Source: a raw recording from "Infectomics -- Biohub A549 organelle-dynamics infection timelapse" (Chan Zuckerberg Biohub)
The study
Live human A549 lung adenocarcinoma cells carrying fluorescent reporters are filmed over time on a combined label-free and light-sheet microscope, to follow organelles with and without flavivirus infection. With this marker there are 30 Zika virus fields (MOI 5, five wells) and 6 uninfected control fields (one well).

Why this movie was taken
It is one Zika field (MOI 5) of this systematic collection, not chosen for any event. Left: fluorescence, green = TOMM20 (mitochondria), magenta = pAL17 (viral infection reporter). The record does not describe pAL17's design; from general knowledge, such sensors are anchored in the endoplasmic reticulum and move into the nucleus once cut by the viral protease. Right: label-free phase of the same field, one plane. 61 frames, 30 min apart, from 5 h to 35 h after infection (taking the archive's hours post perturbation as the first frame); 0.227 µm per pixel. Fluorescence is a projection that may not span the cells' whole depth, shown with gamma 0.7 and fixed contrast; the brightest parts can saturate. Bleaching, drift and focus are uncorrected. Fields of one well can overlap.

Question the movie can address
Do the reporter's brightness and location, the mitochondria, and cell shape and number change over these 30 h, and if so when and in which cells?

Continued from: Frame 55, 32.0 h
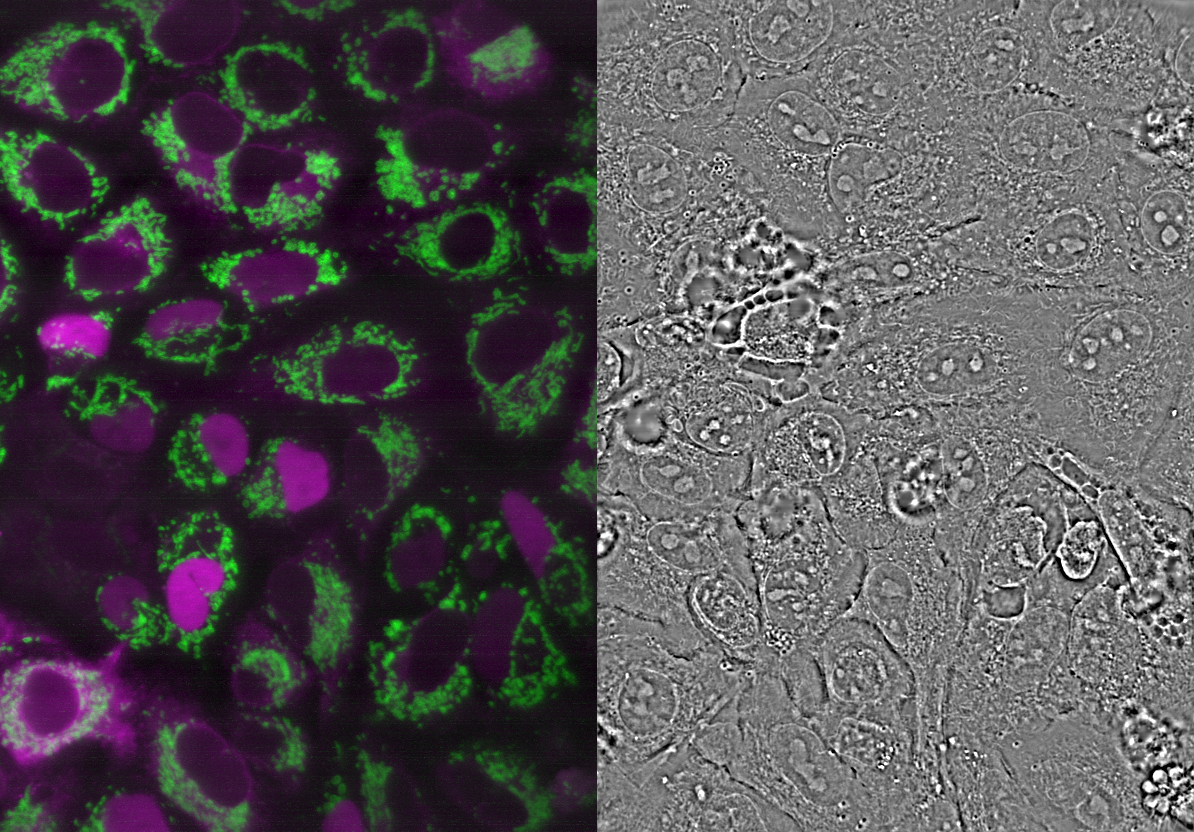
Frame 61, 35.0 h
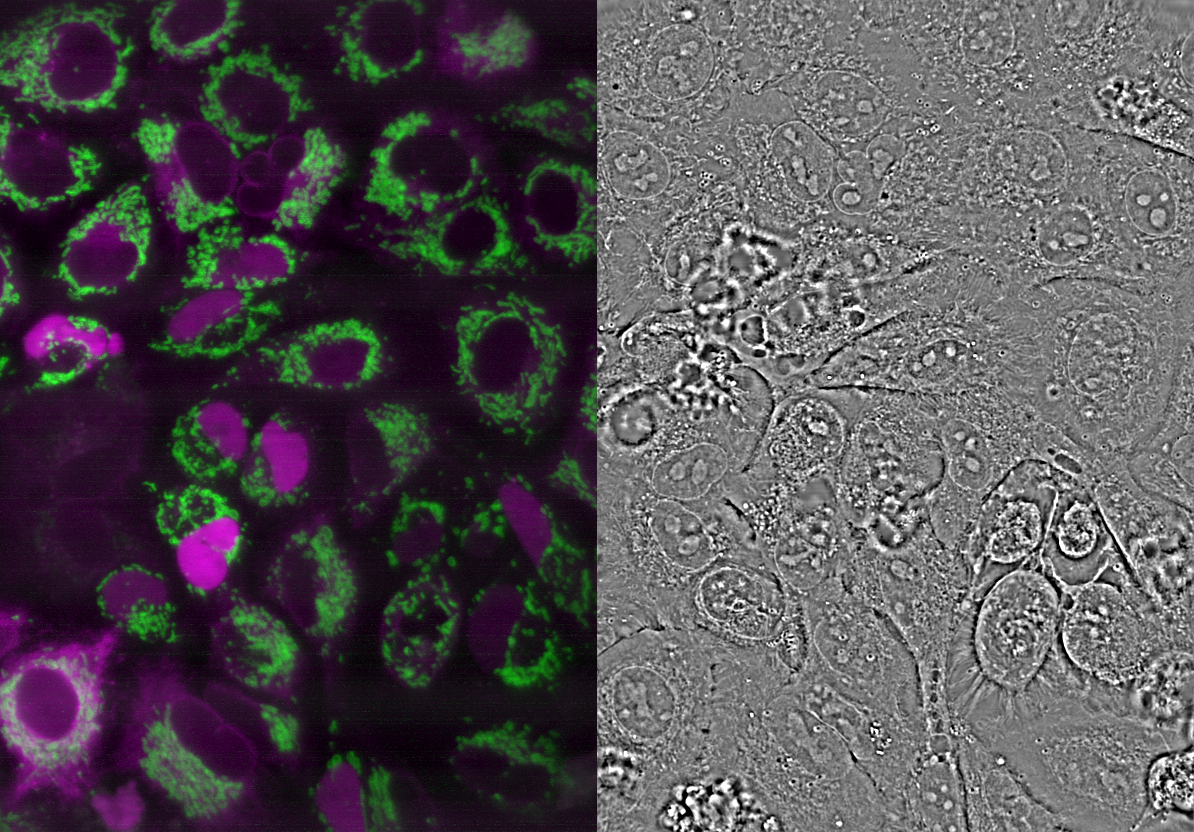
Infected-looking damage and cell division still run side by side at the end, with two more cells dying abruptly. The cell beneath the bright left-edge cell keeps its mitochondria and a faded nuclear pAL17 signal until 34.0 h; by 34.5 h both have nearly vanished amid refractile blebs. A lower-left edge cell blebs at the same time, and its nuclear reporter shrinks to a remnant. Both probably undergo apoptosis with membrane leakage.

The nucleus that began filling late now holds more than twice its 28 h signal and about three times that of its cytoplasm by 34 h, so reporter release is still starting in new cells. The left-edge cell's compact reporter mass curves around a mitochondria-rimmed hollow from 34.5 h and protrudes by 35.0 h. The brightest lower central nucleus faces a similar hollow, perhaps a replication compartment; its total signal rises by about a quarter, so compaction alone no longer explains it.

The flattened-nucleus cell loses most of its large vacuole-like rim yet survives, supporting reversibility. At lower right two cells thicken; one rounds on retraction fibres with scattered mitochondria and no distinct nuclear pAL17, probably entering mitosis. Protease cleavage explains the filled nuclei better than anything seen in uninfected fields, although nothing here stains virus.

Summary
A549 cells began as a spread, proliferating sheet with TOMM20 outlining cell-specific mitochondrial networks and pAL17 in cytoplasmic puncta and, faintly, most nuclei (5 h). Mitosis dominated until about 15 h. As mothers rounded, nuclear pAL17 dispersed and mitochondria scattered; daughters refilled their nuclei and rebuilt their networks, so these changes needed no virus.

From 10 h a second process appeared in spread cells: pAL17 rose in the nucleus while it thinned in the cytoplasm. The left-edge nucleus roughly quadrupled between 9.5 and 15.5 h at nearly constant area. About a third or more of measurable nuclei held over 1.5 times their cytoplasm's signal by 16.5 h; in three uninfected fields nuclei stayed near 0.7. A dengue-tested ER-anchored sensor behaves this way when cut (PMC9640912), so viral cleavage is the best reading, although pAL17's design is undocumented. Blebbing deaths, probably apoptotic, began at 15.5 h and reached about fourteen, mostly from 19.5 h and mainly in reporter-filled cells. Reporter-dim cells still divided at 25.5 and 31.5 h.

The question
Largely yes. Nuclear pAL17 shifts in a subset: at the left edge from 10 h, in several central and left cells by 14.5 to 17.5 h, and in one central cell only from 29.5 h. Compaction adds to it later, as in the lower-left nucleus, but does not start it. Puncta and overall brightness also fall in uninfected fields, so those losses are mostly bleaching, turnover or dilution. Mitochondria of reporter-filled cells gather beside the nucleus instead of ringing it, and in some they shorten into rods and small rings (21 to 25 h), while others keep long strands. Rounding is mitotic early; blebbing and death dominate later, and uninfected fields show no such wave. By eye the field goes from about 36 cells to nearly 50 at 20 h and about 40 at 35 h. Another Zika well shows the same filled nuclei and deaths. The controls come from one well and nothing stains virus, so cause is inferred.

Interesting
1. Reporter-filled nuclei bend around mitochondria-rimmed hollows, and one at the lower left looked split at 20 h without mitosis, then rejoined. In Zika-infected astrocytoma cells nuclei become bean-shaped beside a compact replication compartment, present in 23% of cells at 12 h and 79% at 24 h (PMC8699624); in A549 it is also one-sided (PMC13288479). Confidence is moderate. By contrast the dumbbell and multilobed nuclei of 17 to 21 h are reporter-dim sisters from the 14.0 h division, and apparently similar lobed nuclei occur in an uninfected field, so faulty reassembly is likelier. Stain for dsRNA, NS3, ER and lamin.

2. Reporter release is uneven in time: one daughter of the 14.0 h division filled its nucleus only from 29.5 h, and a lower-left cell at 35 h still has strong cytoplasmic reporter around a dimmer nucleus, as uninfected cells do. Late or second-round infection, or resistance, could explain this. Confidence in the timing is high, in the cause low. Compare a cleavage-dead sensor and block spread with neutralising antibody.

3. Large smooth pockets around two central reporter-filled cells grow and then shrink while the cells survive (20.5 to 35 h), suggesting recoverable blebs or trapped fluid and not fixed ER vacuoles. Confidence is moderate. Image membrane and ER markers in 3D, with and without a myosin inhibitor.

